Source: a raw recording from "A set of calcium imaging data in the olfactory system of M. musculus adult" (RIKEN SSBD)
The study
In vivo two-photon GCaMP imaging of the adult mouse olfactory system, from sensory neurons to mitral/tufted cells, compares activity during nasal airflow and during odors at several dilutions.

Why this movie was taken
It is one trial of a concentration series that includes blank trials and mixtures containing benzaldehyde or valeraldehyde. Here the label is read as a benzaldehyde mixture, 1:100 (proportions unknown). The mouse is tracheotomized, with artificial sniffing, one cycle per 0.6 s (inferred). GCaMP3 reports calcium in mitral/tufted cells, inferred to be dendrites in glomeruli. Both panels show the same 509 x 24 µm strip, 0.66 µm per pixel. Top: gray fluorescence, lightly smoothed. Bottom: dF/F against the mean of 48-53 s, blurred by 4 µm: black no change, red +30%, yellow +80%, white +150% or more, blue -25%, cyan -50%. Each of 207 frames averages 3 scans, 0.106 s apart, covering 48.0-69.8 s of a 73 s recording. Odor times are not recorded; onset near 55 s is inferred from the series. With no motion or bleaching correction, tissue movement or focus drift can mimic dF/F changes.

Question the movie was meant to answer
Does fluorescence along the strip change during the trial, and if so where, when and in which direction?

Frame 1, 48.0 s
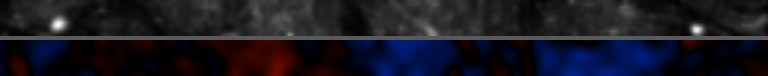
Mitral and tufted cells, the output neurons of the olfactory bulb, are being filmed through the calcium that GCaMP3 reports, probably in the apical dendritic tufts that fill glomeruli. Each glomerulus collects axons from sensory neurons expressing one receptor type. Their glutamate, amplified by external tufted cells and dendrodendritic excitation, depolarizes the tufts, while periglomerular and short-axon cells supply inhibition. Output can therefore rise or fall with odor. Because the trachea is bypassed, artificial sniffing sets nasal airflow, and in other work airflow alone can drive sensory neurons mechanically. The trial asks what a benzaldehyde mixture adds to that.

The cells are now in the reference period, several seconds before the inferred odor onset, but they are not uniform. Dim, finely textured neuropil is split by darker gaps, probably glomerular borders or vessels; two compact bright spots could be cell bodies or thick dendrites cut across. One domain left of the middle sits modestly above its own 48-53 s mean, while two domains to the right sit below theirs. These patches span roughly 50-90 µm, about glomerular size, which suggests glomeruli fluctuating separately, perhaps at different sniff phases. One frame cannot distinguish this from spontaneous activity, noise or tissue movement.

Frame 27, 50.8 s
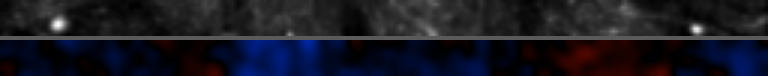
The mitral and tufted tufts are pulsing, with one small burst per inferred sniff cycle and no sustained rise or fall before the inferred odor onset. The domain left of the middle peaks at 48.1, 48.6, 49.3, 49.8 and 50.4 s, up to 9% above its mean, and dips to 1-9% below between most peaks. The rightmost domain does the same slightly later, peaking at 48.2, 48.8, 49.4, 50.0 and 50.6 s, so at 50.8 s it is still modestly raised while the other is already low.

Peaks come about every 0.6 s, the inferred cycle, so airflow is probably driving glomeruli at different delays; in other work sensory neurons and mitral/tufted cells lock to sniffs without added odor [PMC7378796]. This series' blank trial shows the same rhythm, so odor is not needed. The bright spots and fibers hold position, arguing against large sideways movement, though small focus shifts could contribute. Any odor response must outlast or exceed these swings.

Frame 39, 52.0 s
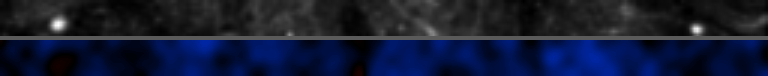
The mitral and tufted tufts keep following the artificial sniff, with glomerular domains peaking at different phases. The domain left of the middle rises at 51.0 and again at 51.6 s. The fiber-crossed domain to its right rises at 51.2 s and, more weakly, at 51.8 s. Nearly the whole strip then falls below its mean at 51.5 and 52.0 s. Each pattern returns after about 0.6 s, one inferred cycle. The rightmost domain lags the one left of the middle by about 0.15 s, which explains why it was still up at 50.8 s: it fires late rather than missing the beat.

Airflow probably drives sensory neurons rhythmically, with receptor type and local inhibition setting each glomerulus's delay. The dips need not mean active inhibition, since a trough in rhythmic drive falls below a mean that includes peaks. The bright spots hold position, and the left one stays near baseline at 52.0 s, which makes uniform dimming less likely, although ventilation-linked focus shifts remain possible. No sustained change has begun.

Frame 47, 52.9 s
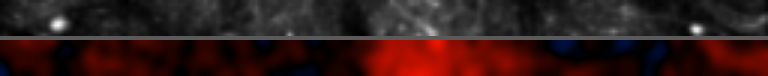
The mitral and tufted tufts of the fiber-crossed glomerulus, just right of the middle, now fire larger bursts on the same sniff rhythm. They are below their mean at 52.0-52.1 s, about 10% above it at 52.3-52.4 s, and back near baseline by 52.7 s. A second, stronger burst reaches roughly +20% by 52.9 s, a little higher on the left. Because calcium clears between the two, the second burst reflects a larger drive in that cycle, not leftover calcium adding up.

The domain farther right shares the first burst but barely the second. The domain left of the middle dips at 51.9 and 52.5 s and recovers to just above baseline at 52.8-52.9 s, so it keeps its rhythm at low amplitude. Burst size therefore varies from cycle to cycle and between glomeruli while timing holds. The rise stops near the dark gap on its left and the fiber stays put, favoring glomerular activity over bulk movement. It precedes the inferred odor onset, so variable airflow drive is likelier, perhaps amplified by external tufted cells, though onset is uncertain.

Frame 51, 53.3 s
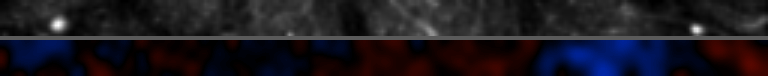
The fiber-crossed glomerulus finishes its burst and clears most of the extra calcium within one sniff cycle. Its mitral and tufted tufts peak at 52.9-53.0 s, and the signal extends into the right part of the domain. It then falls steadily, close to baseline by 53.3 s, with no sign of prolonged excitation.

The signal halves in about 0.15 s, close to the roughly 0.19 s half-decay reported for GCaMP3 in cortical cells [PMC3465963], so drive probably stopped abruptly, through the end of sensory input, local inhibition or both. The domain left of the middle dips at 53.1-53.2 s and recovers by 53.3 s, fitting the trough expected 0.6 s after 52.6 s. The domain to the right falls and stays low at 53.3 s. Lateral inhibition from the active glomerulus could contribute, but airflow phase alone may suffice. Fibers and bright spots hold position, and no sustained response has begun.

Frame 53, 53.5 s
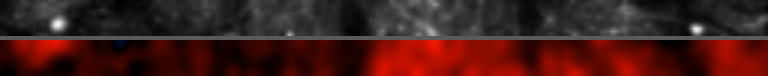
The fiber-crossed glomerulus fires again one inferred sniff cycle after its last burst, now with company. Its mitral and tufted tufts go from near baseline at 53.3 s to roughly +20-25% at 53.5 s, about 0.6 s after the 52.9-53.0 s peak. The domain to its right swings from clearly below its mean to above it, lagging at 53.4 s, while the far right end rises earlier. Neuropil beside the left bright spot also climbs, but the domain left of the middle gains only a little.

Peaks near 52.4, 52.9 and 53.5 s favor rhythmic airflow drive over an isolated spontaneous burst. The right-hand domain rising with its active neighbor weakens my suggestion of lateral inhibition. More synchronous sensory input, perhaps amplified by external tufted cells, could recruit several glomeruli. The fiber stays put and the left bright spot itself stays near baseline, though a small focus shift could contribute. One peak does not show a sustained response.

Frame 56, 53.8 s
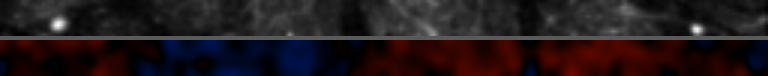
The tufts end this burst in sequence, as expected if one airflow cycle reaches glomeruli with different delays. The far right end fades first, by 53.6 s, while the fiber-crossed glomerulus holds its plateau and its right-hand neighbor is still climbing to a peak of about +20-25%. Both then lose calcium and sit only weakly above their means by 53.8 s. Neuropil beside the left bright spot stays raised until 53.7 s, then also falls.

The domain left of the middle drops out earliest: near baseline at 53.6 s, it is clearly below its mean at 53.7-53.8 s, and the dip spreads to neuropil farther left. This comes about 0.6 s after its 53.1-53.2 s dip, supporting the sniff rhythm. It falls while its neighbors remain active, so lateral inhibition through short-axon and periglomerular cells could deepen the trough, but a different airflow phase would suffice. Opposite changes around steady fibers argue against uniform dimming, though not against local focus effects. Nothing sustained has begun.

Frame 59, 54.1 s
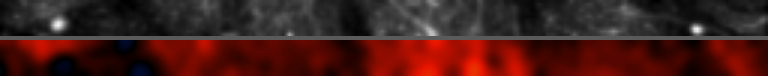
The mitral and tufted tufts of the fiber-crossed glomerulus fire again about one inferred sniff cycle after the last burst, no harder than before, but the burst now recruits more of the strip. They are near baseline at 53.9 s, climb through local hot spots at 54.0 s, and reach roughly +20% across the domain, up to +30% locally, by 54.1 s. The fiber brightens in place, so it is probably an active dendrite, although a focus shift could contribute.

Recruitment is staggered. The domain left of the middle, which barely joined the last burst, recovers first, turning clearly positive by 53.9 s. The far right end also leads, while neuropil near the left bright spot and in the domain inward of it follows. The right-hand neighbor reaches only half its last peak.

Only the extent grows here, so more glomeruli probably receive airflow drive in the same cycle; early odor arrival is the alternative. The blank trial shows no comparable growth before this time, but burst size varies between trials. Whether the trough now fills in will be more telling.

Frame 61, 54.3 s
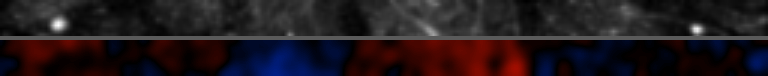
The mitral and tufted tufts end this burst on schedule, so its wider recruitment has not become a sustained response. The domain left of the middle again leaves first, from weakly raised at 54.1 s to mixed at 54.2 s and clearly below its mean at 54.3 s, about 0.6 s after its last dip. That trough did not fill in, which favors variable airflow drive over early odor arrival, though an odor acting on other glomeruli remains possible.

The fiber-crossed glomerulus declines from its left side, to about +7% by 54.3 s, while its right part still holds about +12%. The right part also joined late in the 52.9-53.0 s burst, so it may be a separate glomerulus or a later-firing group of tufts; in other work mitral and tufted cells prefer different sniff phases [PMC7378796]. The fiber dims in place, consistent with calcium clearing from a dendrite. The domain to the right falls slightly below its mean, and neuropil near the left bright spot fades after 54.2 s.

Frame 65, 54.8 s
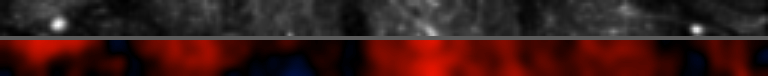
The mitral and tufted tufts reset and then join another wide burst, still on the sniff rhythm. At 54.5 s the fiber-crossed glomerulus is back near baseline, with only its right part weakly raised, and its right-hand neighbor is clearly below its mean. By 54.8 s the first reaches about +20% on its left and +14% on its right, roughly 0.6 s after its last peak, and the neighbor swings to about +10%. Neuropil near the left bright spot and in the next domain inward climbs to about +15%.

The domain left of the middle is weakly active at 54.6-54.7 s and is already back near its mean at 54.8 s, about to dip as its earlier cycles predict. The burst is no larger than the last two, and the preserved timing gives no sustained response yet.

The bright spots hold position, arguing against sideways movement. A small point brightens beside the fiber while the fiber itself shifts by less than 0.2 µm, so the point is probably an active process, though a focus change could contribute there.

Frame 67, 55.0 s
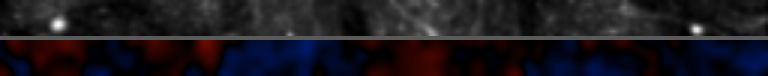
The mitral and tufted tufts let the burst go within about 0.2 s, so activity still ends with the sniff cycle at the inferred odor onset. The fiber-crossed glomerulus falls from about +18% at 54.8 s to roughly half that at 54.9 s and is near baseline at 55.0 s. Its right-hand neighbor drops to or just below its mean, and the far right end is low too. Neuropil near the left bright spot holds until 54.9 s, then fades.

The domain left of the middle dips across its width by 54.9 s while its neighbors are still active, about 0.6 s after its last trough. Its lead over them is therefore kept in every burst, whatever the amplitude, probably set by sensory input timing and local inhibition.

The fall is somewhat faster than the roughly 0.19 s half-decay reported for GCaMP3 in cortical cells [PMC3465963], so drive probably ends sharply and calcium clears quickly in these fine tufts; a small focus change could add to it. The fiber and bright spots stay nearly fixed, limiting sideways movement. No sustained odor response is visible yet.

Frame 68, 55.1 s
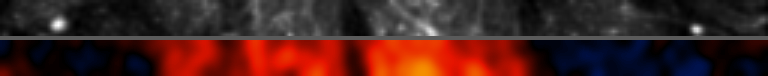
The mitral and tufted tufts now probably begin their odor response. Within one 0.1 s frame, the domain left of the middle jumps from below its mean to about +20-35%, and the fiber-crossed glomerulus goes from near baseline to about +40% on its left and +25% on its right. Both exceed every earlier burst and rise together, about 0.3 s before the fiber-crossed glomerulus's next expected peak, abolishing their usual stagger.

Odor binding to receptors probably opens cAMP-gated channels in many sensory neurons almost at once. Their synchronous glutamate release, amplified by external tufted cells, would override the delays set by airflow.

The response is selective. It stops at the right edge of the fiber-crossed glomerulus and largely spares the dark gap between the two domains. The right-hand neighbor stays slightly below its mean, but it was already low, so this is not evidence of new inhibition. At this moment in the blank trial none of these glomeruli exceeds its ordinary sniff bursts. The fiber and bright spots hold position, making movement an unlikely main cause. Persistence through the next trough is the test still to come.

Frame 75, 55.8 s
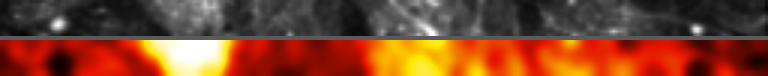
The mitral and tufted tufts now pass the persistence test, so an odor response is the best reading, and glomeruli split by time course. What I called the domain left of the middle at 55.1 s was probably two glomeruli. The wedge-shaped left one climbs from about +20% to +70-80% at 55.2 s, reaches about +150% in its core by 55.6 s and holds there through 55.8 s, its drive probably outpacing calcium clearance.

The rest of that domain peaks near +60% at 55.2-55.3 s, then fades to about +20%, perhaps from weaker input, receptor adaptation or local inhibition. The fiber-crossed glomerulus falls from about +80% to +30-40%, above baseline, then starts to rebound at 55.8 s, near the next sniff.

The right-hand neighbor and far-left neuropil join clearly only at 55.8 s, the neighbor exceeding its earlier bursts. In the blank trial the fiber-crossed glomerulus also bursts, to about +43% at 55.7 s, and the neighbor to about +18% at 55.8 s, while the two left glomeruli do not respond. A change in airflow or residual odor may therefore add to the late recruitment; lower-sensitivity input remains possible. Both bright spots stay near baseline, arguing against uniform brightening, though local focus shifts could contribute.

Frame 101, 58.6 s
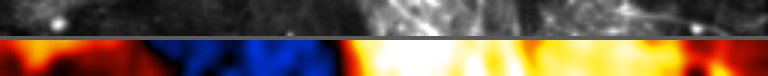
The mitral and tufted tufts now split into sustained excitation and early excitation followed by suppression. The glomerulus just left of the middle drops below its mean by 56.3 s and sinks to about 12% under it by 57 s and 15% by 58.6 s. This outlasts several inferred sniff cycles, so it is no longer an airflow trough. The wedge-shaped glomerulus follows: still strong at 56.3 s, it falls to about +70% at 56.8 s, baseline by 58.2 s and slightly below at 58.6 s.

Strong odor may push their sensory neurons into adaptation or depolarization block, also silencing airflow drive. In other work suppressed mitral/tufted calcium nearly always came with reduced glutamate input [PMC8059884]; lateral inhibition through short-axon and periglomerular cells could still contribute.

The fiber-crossed glomerulus instead reaches about +150% by 56.8 s and largely holds. Its right-hand neighbor climbs past +80% by 56.0 s and stays high, and a thin process leaving it brightens, probably a dendrite. Far-left neuropil peaks near +80%, then partly declines. These three keep pulsing every 0.6 s on top of the raised level, the neighbor swinging between about +80 and +120%, so odor drive is still gated by the sniff. Opposite changes around nearly fixed bright spots make tissue movement an unlikely main cause.

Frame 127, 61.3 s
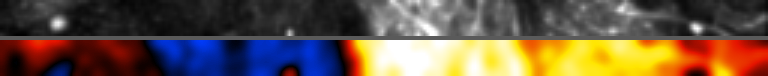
The mitral and tufted tufts hold the split pattern, so excitation and suppression both persist. The wedge-shaped glomerulus, near its mean at 58.6 s, now sits about 14% below it, like its neighbor. Both have lost their sniff rhythm: swings of several percent before the odor shrink to about 1-2%. Silenced sensory terminals that no longer relay airflow would explain this, though lateral inhibition could also hold them down.

The excited glomeruli stay sniff-paced. The fiber-crossed glomerulus, its right-hand neighbor and far-left neuropil dip together about every 0.6 s, at 58.8, 59.4, 60.0 and 60.6 s, and rebound between. The far right end pulses at the same rate but nearly out of step, peaking at 58.9, 59.5, 60.1, 60.6 and 61.2 s, close to the others' troughs. That one rhythm survives in some glomeruli and vanishes in others beside them argues against tissue movement as its source. The right-hand neighbor eases, from peaks near +110% to about +85%, and far-left neuropil declines from cycle to cycle, perhaps through adaptation or inhibition.

A point at the suppressed glomerulus's edge brightens while tissue below the left bright spot dims; a slow tissue shift of up to about 1 µm could explain both.

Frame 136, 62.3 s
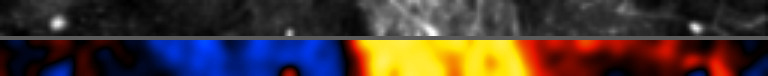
The mitral and tufted tufts are now losing their excitation, probably because odor concentration in the nose is falling. The fiber-crossed glomerulus stays near +130-150% until 61.6 s, then falls to about +80-100% by 62.0 s, still pulsing weakly with the sniff. Its right-hand neighbor drops further, from about +80% to +20% by 62.2 s, and far-left neuropil and the far right end return to about baseline.

The neighbor and far-left neuropil joined late at 55.8 s and now fade most completely, as expected if their receptors have lower sensitivity and lose drive first. At 62.1-62.2 s, when the neighbor's next burst was due, its calcium keeps falling, so this is a loss of drive and not one more sniff trough.

The two suppressed glomeruli stay about 15-20% below their means. If active neighbors were inhibiting them, some release might be expected, so this mildly favors silenced sensory input; however, the fiber-crossed glomerulus remains active and could still inhibit them. The bright spots have shifted by only about 1 µm, too little to explain losses this large across whole glomeruli.

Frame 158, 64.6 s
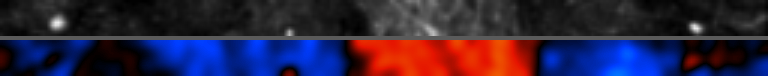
The mitral and tufted tufts keep losing odor drive, and the right-hand neighbor of the fiber-crossed glomerulus crosses from excitation into suppression. It is still weakly raised at 62.3 s, falls below its mean across much of its width by 62.7 s and sinks gradually to about 10% under it at 63.1 s and 17% by 64.6 s, deeper in its core. No burst lifts it above its mean within several inferred cycles, which excludes a long sniff trough.

Low receptor sensitivity could explain its early fading, but not this undershoot. Adapted sensory neurons that relay airflow only weakly are likelier, with lateral inhibition possible.

The fiber-crossed glomerulus declines in sniff-paced steps: its peaks fall from about +90% at 62.7 s to +70% at 63.3, +55% at 63.9 and +48% at 64.4 s, with a trough near +32-36% at 64.6 s. Its earlier bursts cleared within about 0.3 s, so residual odor or slow sensory shutdown probably still drives it, gated by airflow.

The two glomeruli suppressed earlier show no release as this activity wanes, weakening it as their source of inhibition. The left bright spot dims only slightly, arguing against general dimming, though the tissue has drifted 1-2 µm and could add a local contribution.

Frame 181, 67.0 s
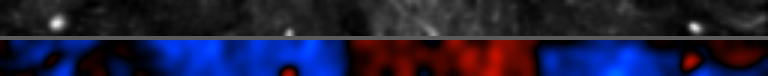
The mitral and tufted tufts of the fiber-crossed glomerulus nearly finish their odor response in one pulse per sniff, each smaller than the last. Peaks of about +45% at 65.0 s, +38% at 65.6 s, +32% at 66.2 s and +24% at 66.8 s alternate with troughs that sink from about +30% at 64.7 s to +10% at 67.0 s. A fading odor residue on top of a steady airflow rhythm would give this staircase.

The far right end pulses every cycle too, at 64.9, 65.5, 66.1 and 66.6 s, so airflow is probably still reaching the epithelium. The right-hand neighbor becomes less suppressed near the 65.0 and 65.5 s pulses, then sinks again: some input probably still gets through, and opposing inhibition from the active glomerulus looks less likely.

The other two suppressed glomeruli stay about 17-20% below their means without clear rhythm, favoring silenced sensory input. Lasting inhibition from elsewhere remains possible, and the tissue has drifted 1-2 µm, which could shift their level but would not by itself remove their rhythm.

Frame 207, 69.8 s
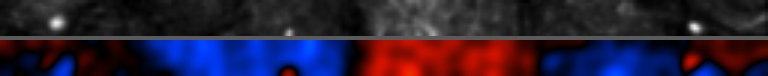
The mitral and tufted tufts of the fiber-crossed glomerulus have probably returned to mostly airflow-driven bursts. They peak at about +20-25% once per cycle, at 67.4, 67.9, 68.5, 69.2 and 69.8 s, and sink to about +5-10% between. The peaks no longer shrink and match the larger pre-odor bursts in size, but the troughs stay slightly above the reference mean, so a little odor drive or a raised baseline may remain.

The right-hand neighbor stays 10-15% below its mean but becomes less suppressed with these peaks, so some airflow input probably reaches it. The wedge-shaped glomerulus and its neighbor remain about 20% and 17% down with no clear rhythm, over 10 s after suppression began. Prolonged sensory silencing best fits this, though lasting inhibition remains possible. Slow drift of 1-2 µm may affect the levels, but the rhythm persists in the glomerulus beside them. The odor therefore leaves glomeruli in different states: one rhythmic again, one partly suppressed and two still silenced when the movie ends.

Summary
Olfactory sensory neurons expressing one receptor type converge on a glomerulus, where their glutamate, shaped by local excitation and inhibition, sets calcium in mitral and tufted tufts. From 48 to 55 s, every glomerulus pulsed once per 0.60 s, the inferred sniff cycle, with its own delay and bursts that grew from about 10% to 20-25%, as airflow-driven input would predict. At 55.1 s, the left glomeruli and the fiber-crossed one jumped together, probably at odor arrival. The wedge-shaped glomerulus reached about +150% by 55.6 s, then fell to baseline by 58.2 s and below it afterwards. Its neighbor, just left of the middle, peaked near +60% and was below its mean by 56.3 s. The fiber-crossed glomerulus reached about +150% by 56.8 s and largely held until 61.6 s; its right-hand neighbor joined at 55.8 s, and both kept pulsing with the sniff. Excitation faded from about 62 s. By 69.8 s the fiber-crossed glomerulus was back at burst size, its right-hand neighbor was about 10% below its mean, and the first two remained 17-20% down with no rhythm.

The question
Yes: fluorescence changes in place, time and direction, and the movie shows this clearly. At 53.5 and 54.8 s, tufts show only brief bursts. At 61.3 s, the fiber-crossed glomerulus and its right-hand neighbor are strongly excited while the two glomeruli left of the middle are suppressed; at 69.8 s, three glomeruli are below their means. The blank trial shows the same sniff rhythm and neither the response nor the lasting suppression of the two left glomeruli, so those belong to the odor. It does show a weaker rise, to about +43% in the fiber-crossed glomerulus at 55.7 s and +45% in its right-hand neighbor at 57.1 s, fading by 62 s, so part of the excitation there may come from airflow change or residual odor. Slow drift of 1-2 µm cannot explain opposite changes in neighboring glomeruli, or a rhythm lost in only two. Why fluorescence changes is only partly answered: odor timing is inferred, and calcium in the output neurons cannot separate silenced sensory input from inhibition.

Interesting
1. Two glomeruli go from excitation to suppression lasting beyond 10 s and lose their sniff rhythm. The valeraldehyde-mixture trial at 1:100 repeats the sequence. At 1:2700 the same glomeruli stay excited longer, and in the valeraldehyde trial they stay below their means for several seconds after their neighbors' excitation has ended, which favors silenced sensory neurons over lateral inhibition from those neighbors. In other work, suppressed mitral/tufted calcium usually came with reduced glutamate input [PMC8059884], and sensory neurons lacking olfactory marker protein fell silent through sustained depolarization [PMC7198493]. I am confident of the sequence, moderately of the cause. Imaging sensory terminals alongside tufts, with GABA receptor blockers and longer recovery, would test it.

2. The right-hand neighbor joins about 0.7 s late, fades before the fiber-crossed glomerulus and then undershoots. The blank shows a small rise at nearly the same time, so the delay may partly reflect the delivery system and not only receptor sensitivity; the undershoot, absent from the blank, may reflect adaptation. Confidence is moderate for the timing, low for the mechanism. Test each mixture component alone across dilutions, with measured odor concentration and flow.

3. Glomeruli peak at different sniff phases before odor, and the delays of the fiber-crossed glomerulus (0.10-0.14 s) and its neighbor (0.14-0.16 s) behind the one left of the middle repeat across three odor trials, with shorter lags in the blank. At 55.1 s the left glomeruli and the fiber-crossed one rise together, as if strong odor synchronizes inputs that airflow staggers. In the valeraldehyde-mixture trial at 1:100, however, the fiber-crossed glomerulus follows only at 55.9 s. Confidence is good for the delays, low for the synchrony. Test with recorded sniff pressure, faster imaging, varied sniff rates and repeated odor and blank trials.

